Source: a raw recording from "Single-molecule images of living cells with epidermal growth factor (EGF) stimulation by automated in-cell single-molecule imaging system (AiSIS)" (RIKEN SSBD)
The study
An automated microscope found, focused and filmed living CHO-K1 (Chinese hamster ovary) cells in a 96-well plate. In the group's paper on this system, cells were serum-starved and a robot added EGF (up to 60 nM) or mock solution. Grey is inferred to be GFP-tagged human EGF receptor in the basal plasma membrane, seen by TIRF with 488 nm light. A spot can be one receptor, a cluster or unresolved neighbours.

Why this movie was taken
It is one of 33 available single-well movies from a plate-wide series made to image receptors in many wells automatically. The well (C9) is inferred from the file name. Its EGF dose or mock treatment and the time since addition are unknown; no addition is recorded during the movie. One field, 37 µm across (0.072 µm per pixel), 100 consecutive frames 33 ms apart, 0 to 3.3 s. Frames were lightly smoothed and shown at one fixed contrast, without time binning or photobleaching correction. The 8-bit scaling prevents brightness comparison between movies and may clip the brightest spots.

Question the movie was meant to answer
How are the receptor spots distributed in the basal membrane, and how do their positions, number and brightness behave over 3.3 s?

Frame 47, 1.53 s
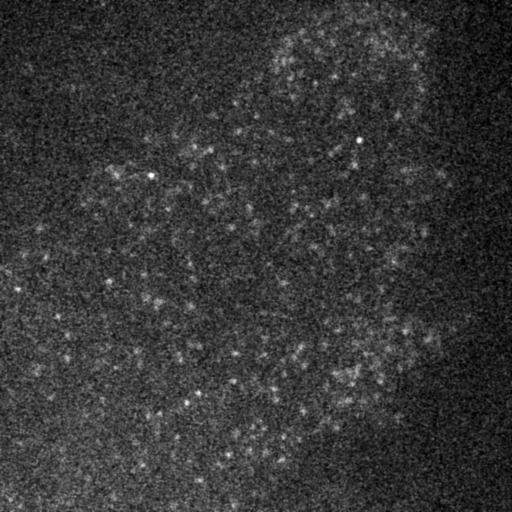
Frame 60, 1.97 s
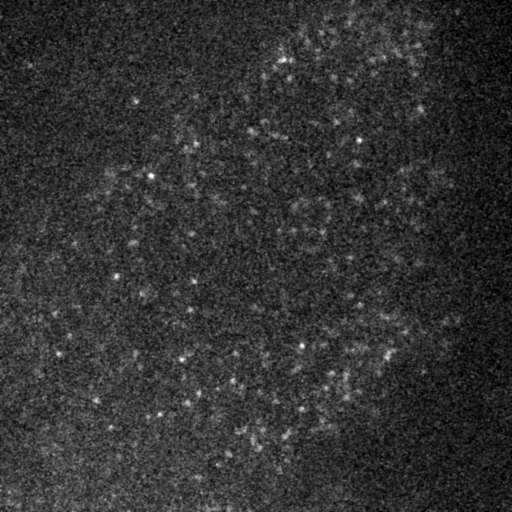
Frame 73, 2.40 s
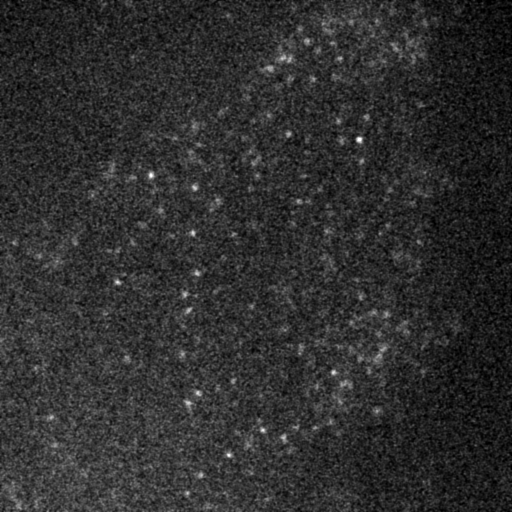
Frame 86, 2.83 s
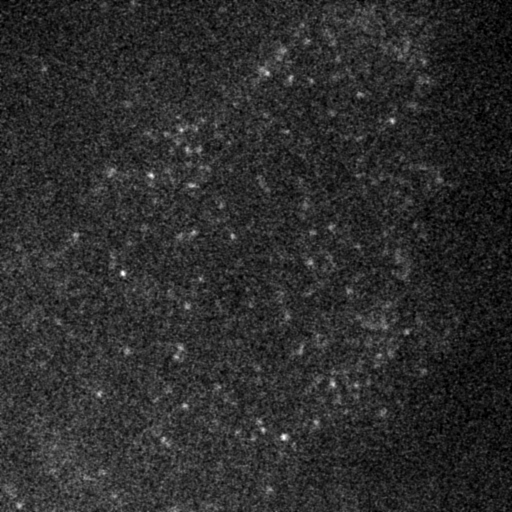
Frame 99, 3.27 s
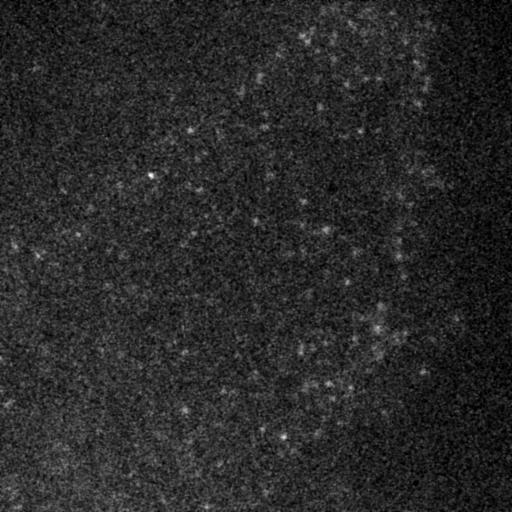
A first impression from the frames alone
The surviving receptors increasingly outline the cell edge, as if fresh receptors enter from the upper membrane. Seen in frames: from about 1.3 s the upper protrusion shows an arch of receptors around a poorer core, and by 2.8 to 3.3 s many remaining spots lie along the upper-left margin, the right edge and the protrusions while the left and lower interior is nearly empty. The summary notes slower loss in protrusions but not a growing rim. Established knowledge: TIRF bleaches basal membrane most strongly, and unbleached upper-surface receptors can diffuse round the edge. Inference: at about 0.3 µm²/s they would penetrate roughly 1 to 2 µm in 3 s, plausibly matching a thin rim. If so, the rim is an accidental recovery-after-bleaching experiment. Edge folding or uneven illumination are alternatives.

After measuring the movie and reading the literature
Cell-edge receptors fade slower, mainly along one margin
In one cell, labelled receptors near the edge disappear somewhat more slowly than those inside as the label bleaches, but only one of five edge stretches ends as a thin rim, and the pattern does not match fresh receptors diffusing in all round the edge.

The decisive tests (fixed cells, an illumination map, replicate wells) are not available, and no second movie could be opened. Everything here is one cell.

Receptor spots on the underside of this cell vanish over 3.3 s. The first reader saw survivors increasingly trace the edge and proposed that unbleached receptors were arriving from the upper membrane. The first half is partly right; the second is not supported.

Relative to the deep interior, spots within 2 µm of the edge become more enriched: 1.16-fold early, 1.70-fold late. This is slower loss, not accumulation: edge density in the upper sectors itself halves. By mean intensity the whole-cell difference is smaller. Nor is it an outline. Only 1 of 5 edge stretches, 14 µm at upper left, keeps a sharp rim (48% of its starting signal versus 20% inside); the other four have rim/inner ratios of 0.89-1.15. That one rim is robust: 15 of 16 blocks agree, and it survives edge shifts and removal of its brightest blocks. It was visible early too.

Would supply from above look like this? Tracked receptors diffuse at about 0.09-0.1 µm²/s, in the source paper's range, though the linking radius may miss fast ones. With net loss near 0.45/s, fresh receptors should penetrate about half a micrometre and be densest at the edge itself. Retention is instead flat to about 2 µm and shades off over 3-5 µm. For the whole cell a fixed, edge-graded loss rate fits better than an unbleached boundary; in the right and lower-right sectors a uniform rate does as well. In simulations, supply at all edges gives the other four margins a mean ratio of 1.42-1.63; 1.01 was observed, matched in 3-5% of runs. This disfavours all-round supply; it does not exclude it.

The upper-left rim remains unexplained. It nearly levels off after the first second while the membrane behind it keeps fading. Chance gives some margin this contrast in 3% of supply-free runs, but supply simulations rarely reach it either. Local supply, a fold along the edge, or locally uneven loss all fit something; inward entry was not seen. Uneven excitation may contribute, since a smooth field absorbs about half of the edge effect, but edge spots in the upper sectors are not dimmer.

The passages read in the source paper do not treat edge-dependent loss; single-molecule recovery from unbleached membrane is established. Inference: bleaching exposes ordinary regional unevenness, with one local rim of unknown cause.

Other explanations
1. Supply from the upper membrane at all edges: about 7%. Against: only 1 of 5 stretches shows it; predicted retention in the outermost 0.5 µm is 0.69 (D=0.1) or 0.80 (D=0.3), measured 0.38; mean ratio of the other four margins is 1.01, matched or undercut in 3% and 5% of supply simulations (medians 1.42, 1.63). Single margins do not exclude it (17-33% of supply runs fall at or below the observed value). A partly bleached reservoir or both membranes lying in the evanescent field would weaken the test. 
2. Supply at the upper-left margin only: about 20%. For: near level-off; 15 of 16 blocks, not a few bright patches; along-rim pattern decorrelates within 1.6 s. Against: supply simulations also rarely reach 2.45 there (97% at or below); no inward flux was demonstrated. 
3. Fold or ruffle along the upper-left edge: about 30% for that margin. For: line visible early; two persistent, slowly shifting bright patches; late edge spots brighter there (14.8 vs 11.9 excess). Against: the effect stays at 2.16-2.43 after dropping the brightest blocks; decorrelation. 
4. Weaker excitation away from the centre: about 25% as contributor. For: a smooth field takes up about half of the edge term; the centre loses most (0.19). Against: late edge spots in the upper sectors are not dimmer than central ones (11.1 and 14.8 vs 10.5), although thresholding and overlap blunt this; a smooth field does not give a rim 1 µm wide. 
5. Chance: about 5% for the whole-cell trend, about 5-10% for the best of five margins (simulation 3%). 
6. Detection crowding or hand-drawn edge: unlikely alone.

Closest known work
Nearest: PMC10257147 (opened in passages): TOCCSL, single-molecule recovery after bleaching part of the membrane; unbleached molecules enter from the non-illuminated membrane, and diffusion at the aperture edge during bleaching matters. Same: the proposed principle. Differs: aperture-defined bleach with dark recovery, simulated; no natural cell edge. Left as new: only a description of one local rim under continuous TIRF in one cell. 
PMC6650801 (opened in passages): EGFR-eGFP in CHO cells, FCS and strip FRAP, D 0.067 before and 0.040 µm²/s after EGF by FRAP (0.11 and 0.07 by FCS), immobile fraction about 0.14. Same receptor and cell type; FCS in the upper membrane; no edge rim in the passages read. 
PMC7443568 (opened in passages): membrane topography changes the amount of marker in the focal volume; supports folding as a rival; no EGFR rim. 
PMC11236984 (abstract only): ordinary TIRF has Gaussian, fringed illumination; supports uneven excitation. 
PMC6271172 (abstract only): pixel-wise bleach-rate mapping in cell membranes. 
PMC6076334 (passages): source system; no edge analysis found.

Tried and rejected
Could averaging or processing have produced it? The 8-bit scaling, smoothing and fixed contrast apply equally to rim and interior, and no projection was in the file. My averages (10, 25 and 30 frames) can make moving spots look like a continuous line; single frames 95-100 show separate spots and short streaks. Choosing one of five margins inflates its ratio. The fixed contrast makes faint interior spots vanish by eye, exaggerating the outline. 
Automatic footprint masks leaked into haze at left; the edge was drawn by hand, and shifts of ±0.4 µm do not change the result. Directional motion of tracks: no consistent inward drift (0-1 µm late +0.14 ± 0.09 µm/s; early +0.15 ± 0.07; other zones near 0), but diffusive supply gives no net drift per molecule and track starts are dominated by detection losses, so this does not discriminate. Track starts per spot at 0-1 µm late 3.2 per second versus 2.1-2.7 elsewhere, with losses also higher (3.4 vs 3.0-3.4): not usable. Full-image simulation with added noise was too noisy and was replaced by 40 particle simulations per condition.

